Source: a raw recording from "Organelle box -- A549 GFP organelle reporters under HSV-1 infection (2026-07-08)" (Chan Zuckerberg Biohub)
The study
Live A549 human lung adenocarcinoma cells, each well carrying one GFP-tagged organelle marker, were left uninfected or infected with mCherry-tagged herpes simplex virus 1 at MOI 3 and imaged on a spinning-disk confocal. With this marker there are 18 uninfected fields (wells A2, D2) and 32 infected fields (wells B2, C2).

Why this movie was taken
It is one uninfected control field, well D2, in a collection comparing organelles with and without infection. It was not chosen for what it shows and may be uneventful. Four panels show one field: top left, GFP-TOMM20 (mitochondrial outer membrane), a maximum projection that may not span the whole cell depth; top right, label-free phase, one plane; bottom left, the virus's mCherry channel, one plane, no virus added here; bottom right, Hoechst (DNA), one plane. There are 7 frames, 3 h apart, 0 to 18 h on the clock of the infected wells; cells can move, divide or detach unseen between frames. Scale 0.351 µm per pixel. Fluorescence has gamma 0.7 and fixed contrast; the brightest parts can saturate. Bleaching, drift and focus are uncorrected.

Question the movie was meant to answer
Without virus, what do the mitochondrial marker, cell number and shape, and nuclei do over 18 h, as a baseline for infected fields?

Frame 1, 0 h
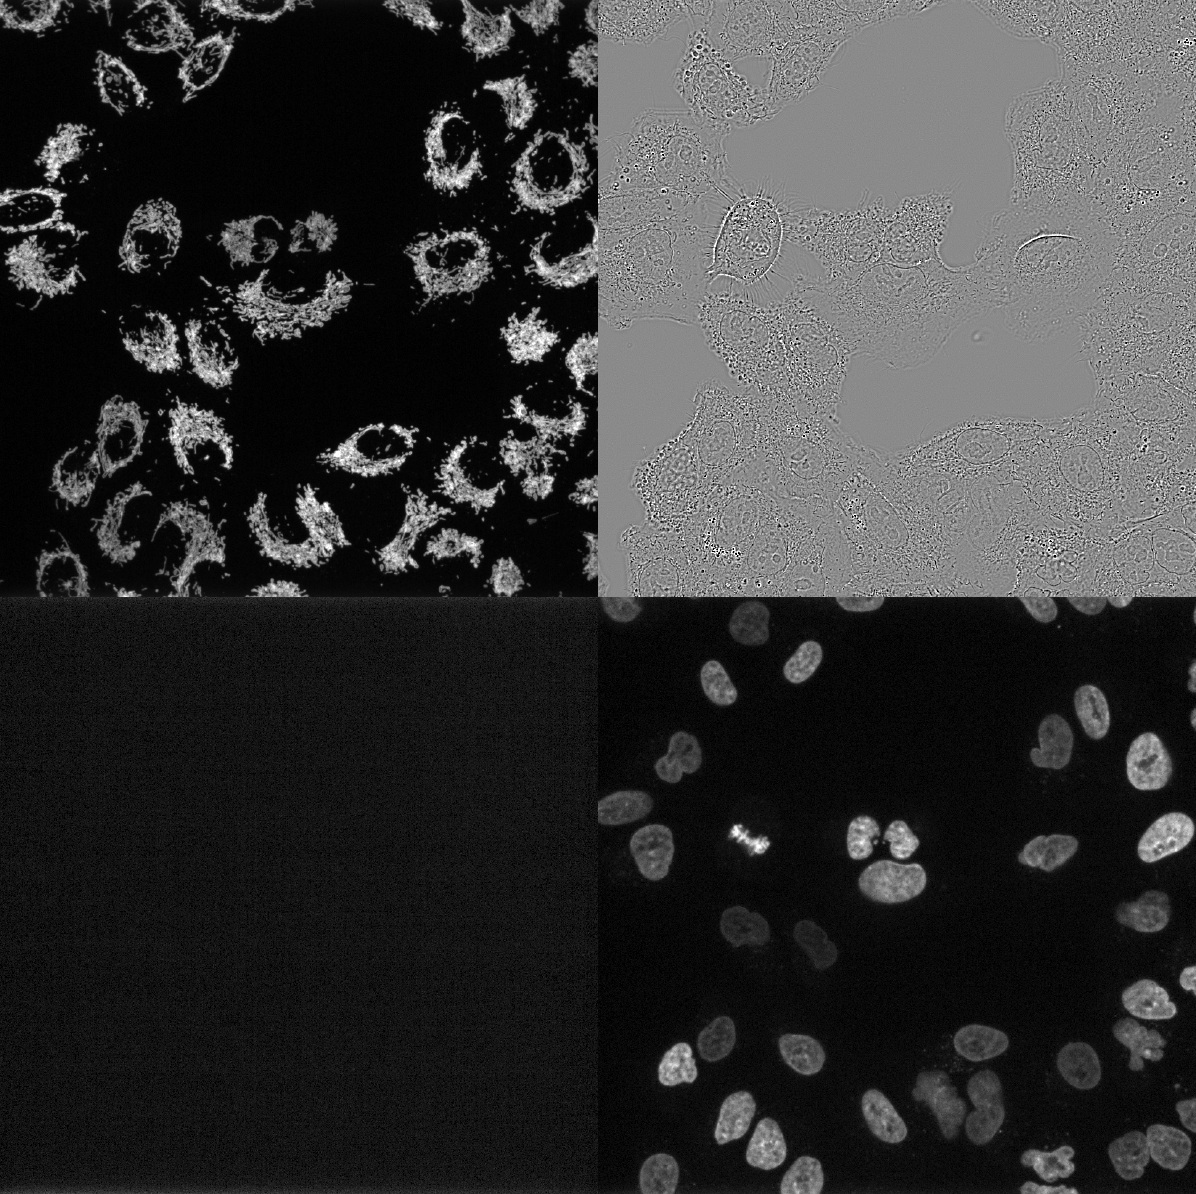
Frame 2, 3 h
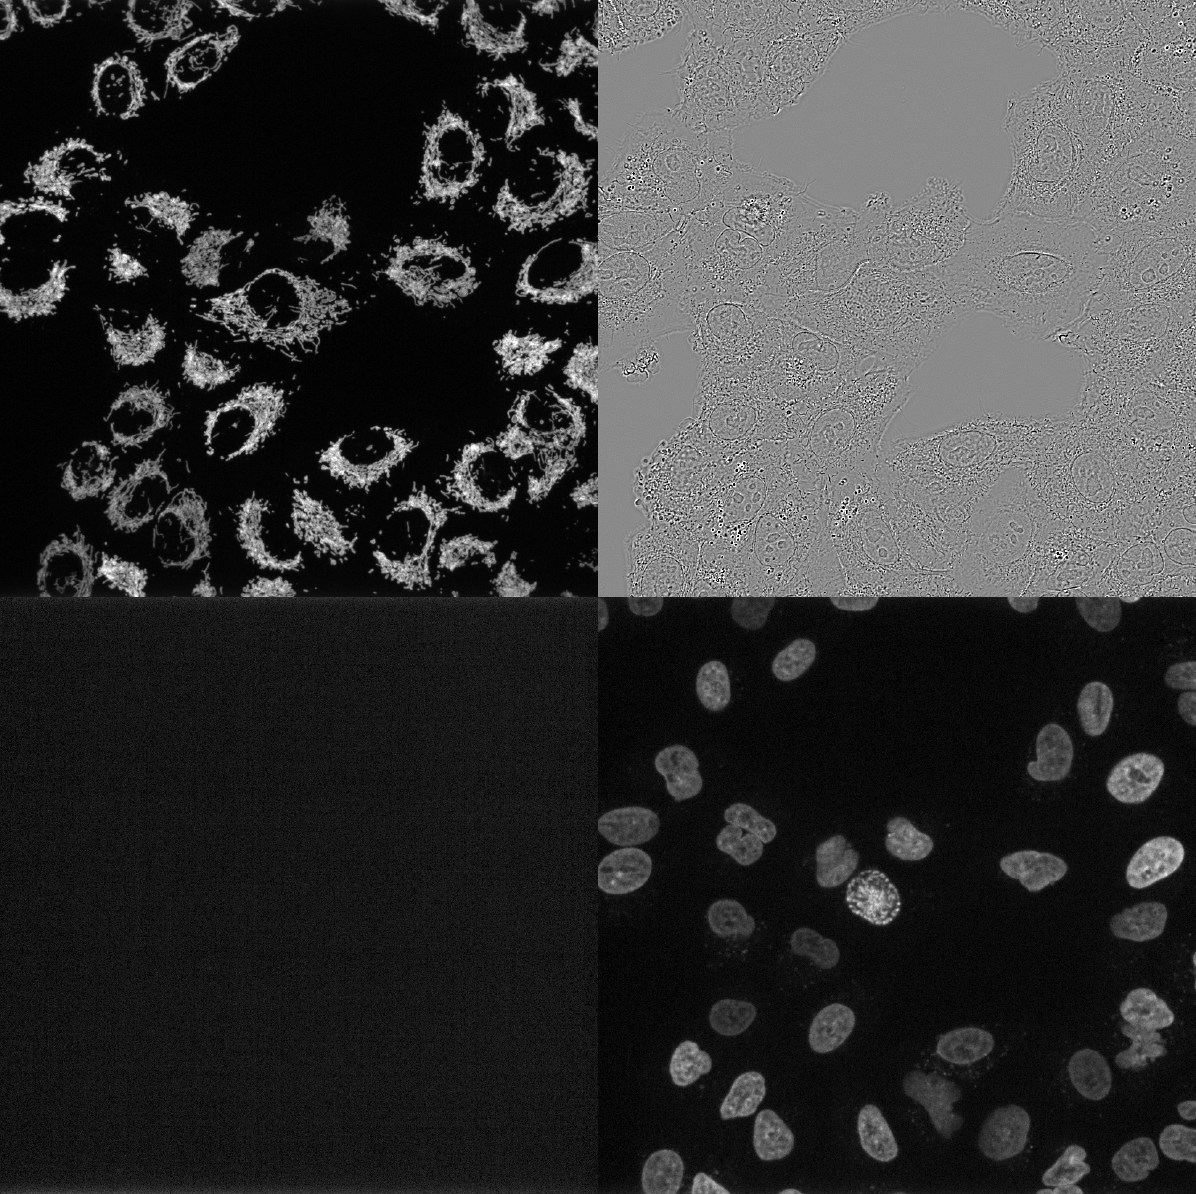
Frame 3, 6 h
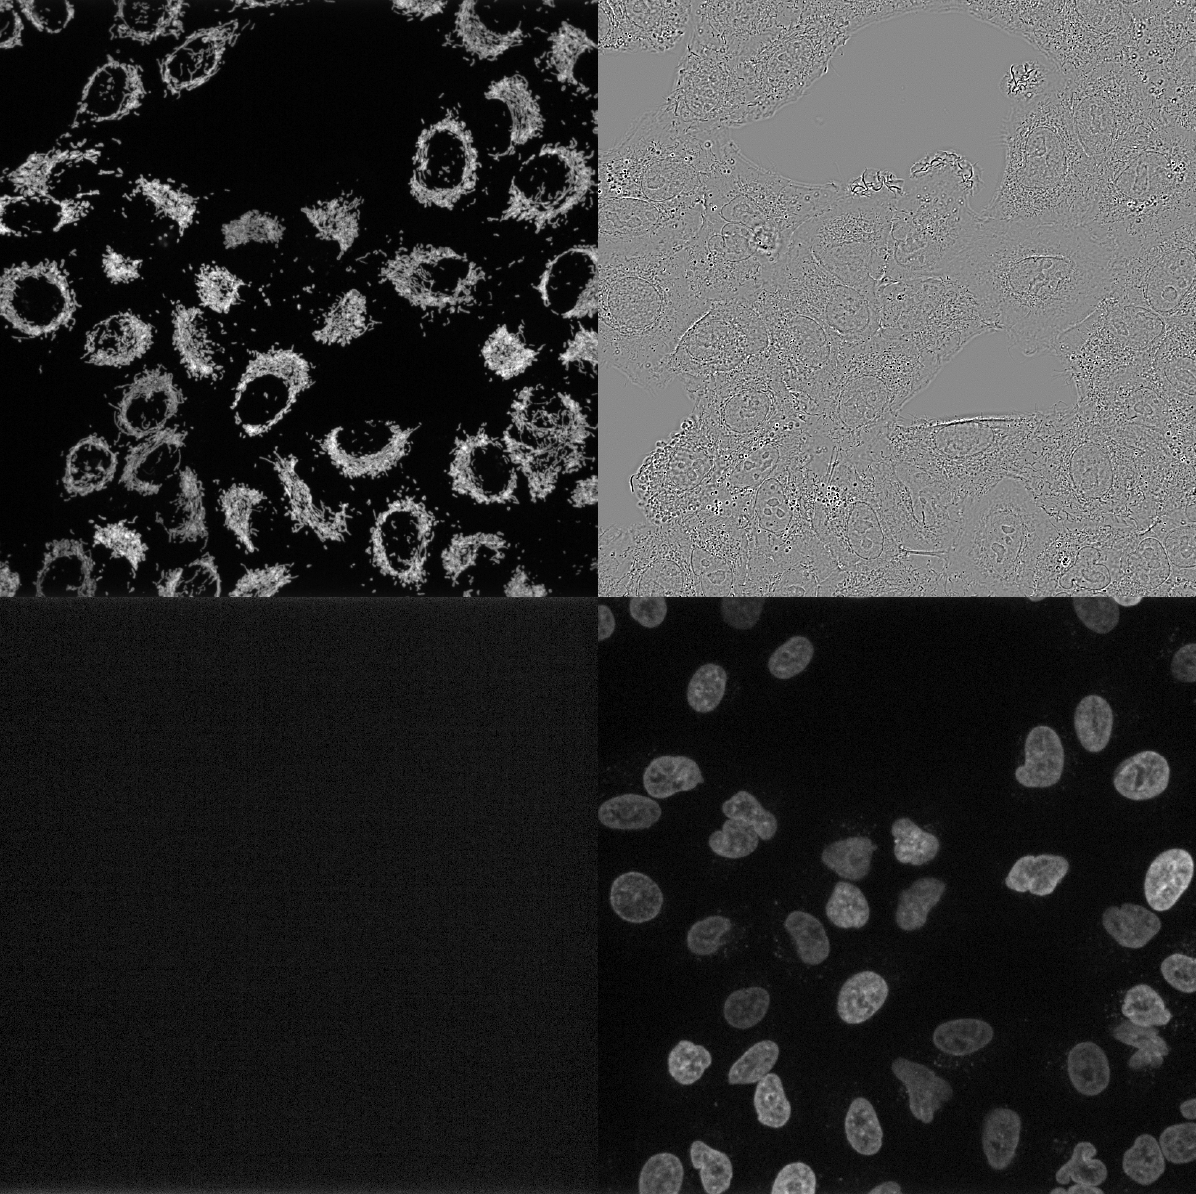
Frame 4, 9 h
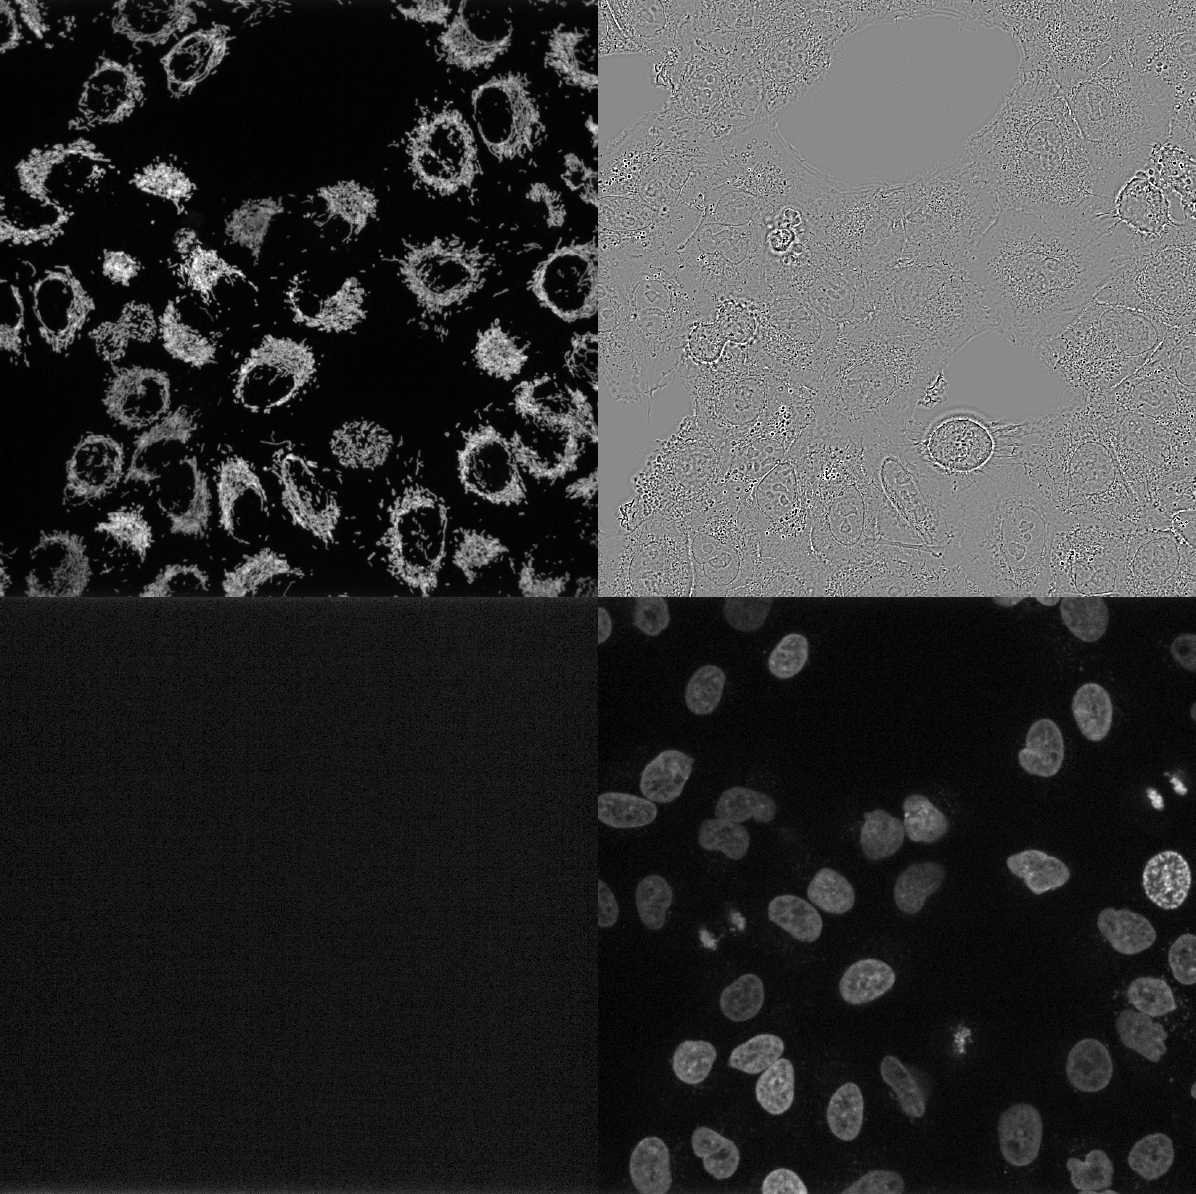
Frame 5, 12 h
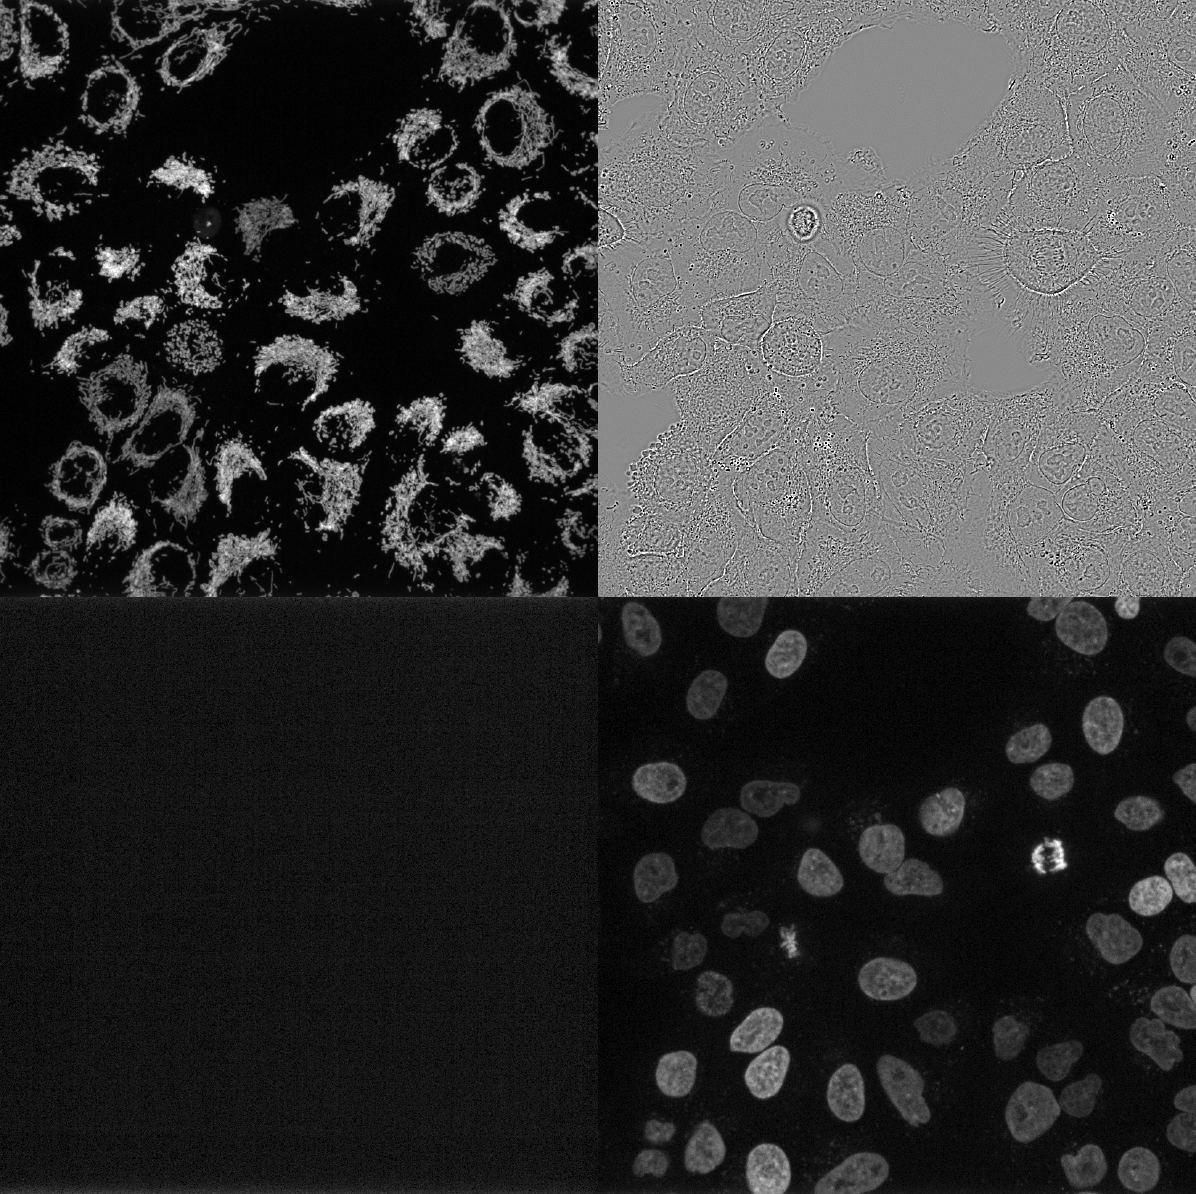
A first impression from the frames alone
Extranuclear Hoechst specks increase faster than the nuclei while nuclear Hoechst falls. Measured in the earlier analysis: detected specks rose about fourfold, against about a 1.5-fold rise in nuclei and about a 40% fall in median nuclear signal. A second field of the same well behaved likewise. Inference: dye may be moving into lysosomes, or the specks may be mitochondrial DNA, nuclear fragments or mycoplasma. The rise against a falling nuclear signal argues against simple gain or focus change, but one imaged plane and crowding could bias detection.

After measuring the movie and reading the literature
DNA dye specks outside nuclei increase over time
In three of four fields of uninfected lung cancer cells, dye-positive dots outside the nucleus became about 2.6 to 3.8 times more common per nucleus over 18 hours while the nuclei dimmed (the fourth rose until it lost focus); what the dots are, and why they increase, was not tested.

Untested first: no lysosome, DNA or TFAM label, Hoechst z-stack, unstained cells or mycoplasma test is available, so the identity of the dots and the cause of their rise are inference.

The first reader is right about the pixels. In uninfected field D2_4, extranuclear Hoechst dots rise from 43 to 246 in 18 h while segmented nuclei rise from 46 to 70: 0.93 to 3.51 dots per nucleus, with a dip at 9 h and a large step in the first 3 h. Median nuclear signal falls about 30%. Dots per nucleus rise in 4 of 4 uninfected fields to 15 h and in 3 of 4 to 18 h; the fourth, A2_0, drops back when it blurs. Cell-free ground stays far below cytoplasm, although its count rises slightly, and noise is nearly flat. One pair of nuclei, chosen by eye, rose from 15 to 89 dots by 15 h.

Could data handling produce this? Hoechst is one slice, so projection cannot create the dots. A shift of plane or thicker cytoplasm could expose more of them, and focus clearly changes the count. Main-field nuclear edges do not sharpen, and the slope survives adjustment for edge width, but a shift within the cell cannot be seen. The GFP projection does weaken the mitochondrial test and defines the cell mask. Gamma, 8-bit depth and downsizing hide the faintest dots.

The reader's inference of dye moving from nuclei to dots is only partly supported. Summed nuclear signal is nearly constant from 3 to 18 h in 4 of 4 uninfected fields while nuclei multiply, so the later dimming is largely dye spread over more nuclear area. But all 4 lose 9-30% in the first 3 h, and the pair dimmed about 60% without a division seen, so other losses exist. The dots hold well under 1% of nuclear signal (underestimate).

On identity, dots lie in GFP-brighter cytoplasm than controls (215 against 179), which favours mitochondria. Yet no GFP peak is centred on them, and their local GFP percentile (0.52-0.54) is near random (0.51), below simulated mitochondrial members (0.61-0.81). Vesicle trapping is my favoured reading at 55%; nucleoids remain possible.

Infected fields show no comparable rise (0 of 2), though those cells are altered. The nearest paper opened, PMC1977212, shows Hoechst loss and transfer between cells; the dot time course is all that is left as new. Practical value: a caution, limited to these two wells, that extranuclear Hoechst dots occur without virus.

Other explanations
1. Mitochondrial nucleoids as the majority (about 20%). For: specks lie in GFP-brighter cytoplasm than controls (215 against 179; paired difference 35.6±3.8); fine-scale GFP correlation peaks at or within 1 px of zero shift (r 0.038 early, 0.022 late); faint specks at percentile 0.533±0.005. Against: no GFP peak centred on specks (centre minus ring -2.0±2.3, same as control); GFP percentile 0.535±0.005 or 0.522±0.004 against 0.512±0.008 random and 0.807 / 0.742 / 0.666 / 0.611 for simulated members with 0 / 1 / 2 / 3 px error; bright specks 0.510±0.010. The simulation does not model projected GFP against one Hoechst plane, so this is weak exclusion.
2. Focus, plane or crowding as the main cause (about 12%; certainly a contributor). For: A2_0 at 18 h. Against: main-field edges do not sharpen (2.50 to 2.62 px), specks per cytoplasmic area also rise, trend survives adjustment. Edge width cannot detect a shift of plane within a cell.
3. Mycoplasma (about 6%). For: dots increase, and density outside the GFP mask rises too (A2_2 0.07 to 4.41, D2_8 0.00 to 4.37 per 10,000 px), perhaps thin cell edges. Against: still far below cytoplasm; cells differ strongly.
4. Nuclear fragments or micronuclei (about 4%). Against: many small dim dots beside intact nuclei.
5. Blue autofluorescence (about 3%): needs unstained cells.

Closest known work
Nearest, opened: PMC1977212: Hoechst 33342 in spheroids and tumours; about half the fluorescence leaves dispersed V79 cells in 2-3 h, and dim cells gain dye from bright ones. Same: nuclear dye is lost and redistributes. Differs: flow cytometry, no cytoplasmic specks. Left as new: only the count of extranuclear Hoechst specks over 18 h in A549, mechanism unknown.
PMC11468280 (opened at keywords): the lowest Hoechst doses fail to last in multiplying cells. Differs: 4x counting, no puncta in the passages read.
PMC6143240 (opened at keywords): DNA dyes, including DAPI, label mitochondrial nucleoids in live cells; bears on rival 1.
PMC12270630 (abstract only): mycoplasma and degraded host DNA both give small spots.
PMC6756094 (abstract only): a fluorescent drug trapped in acidic vesicles; analogy only.
PMC7674423 (abstract only): Hoechst is protonatable, which changes its emission.
PMC6123973, PMC3599614 (searched inside): no speck result found.
I found no paper reporting a time course of Hoechst puncta, but the search covers titles and abstracts only.

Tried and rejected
- First nuclear mask swallowed bright specks; replaced. The new mask still swallows the most speckled cytoplasm (A2_0 pair at 18 h).
- First edge-width script returned NaN; redone with half-maximum contours.
- Edge gradient at a fixed threshold seemed to sharpen, but is biased by nuclear brightness.
- Edge width alone did not predict specks with the narrow mask (-0.577±0.569), only together with time.
- Channel misregistration: best shifts mostly within 1 px of 0, with outliers up to 3 px.
- Evening-out of dye between nuclei: coefficient of variation did not fall consistently (main 0.48 to 0.47), against simple transfer from bright to dim cells.
- mCherry percentile at specks 0.538±0.004 had no matched null, so it is not used.
- Phase at speck positions: difference -0.69±0.30, no clear centre.

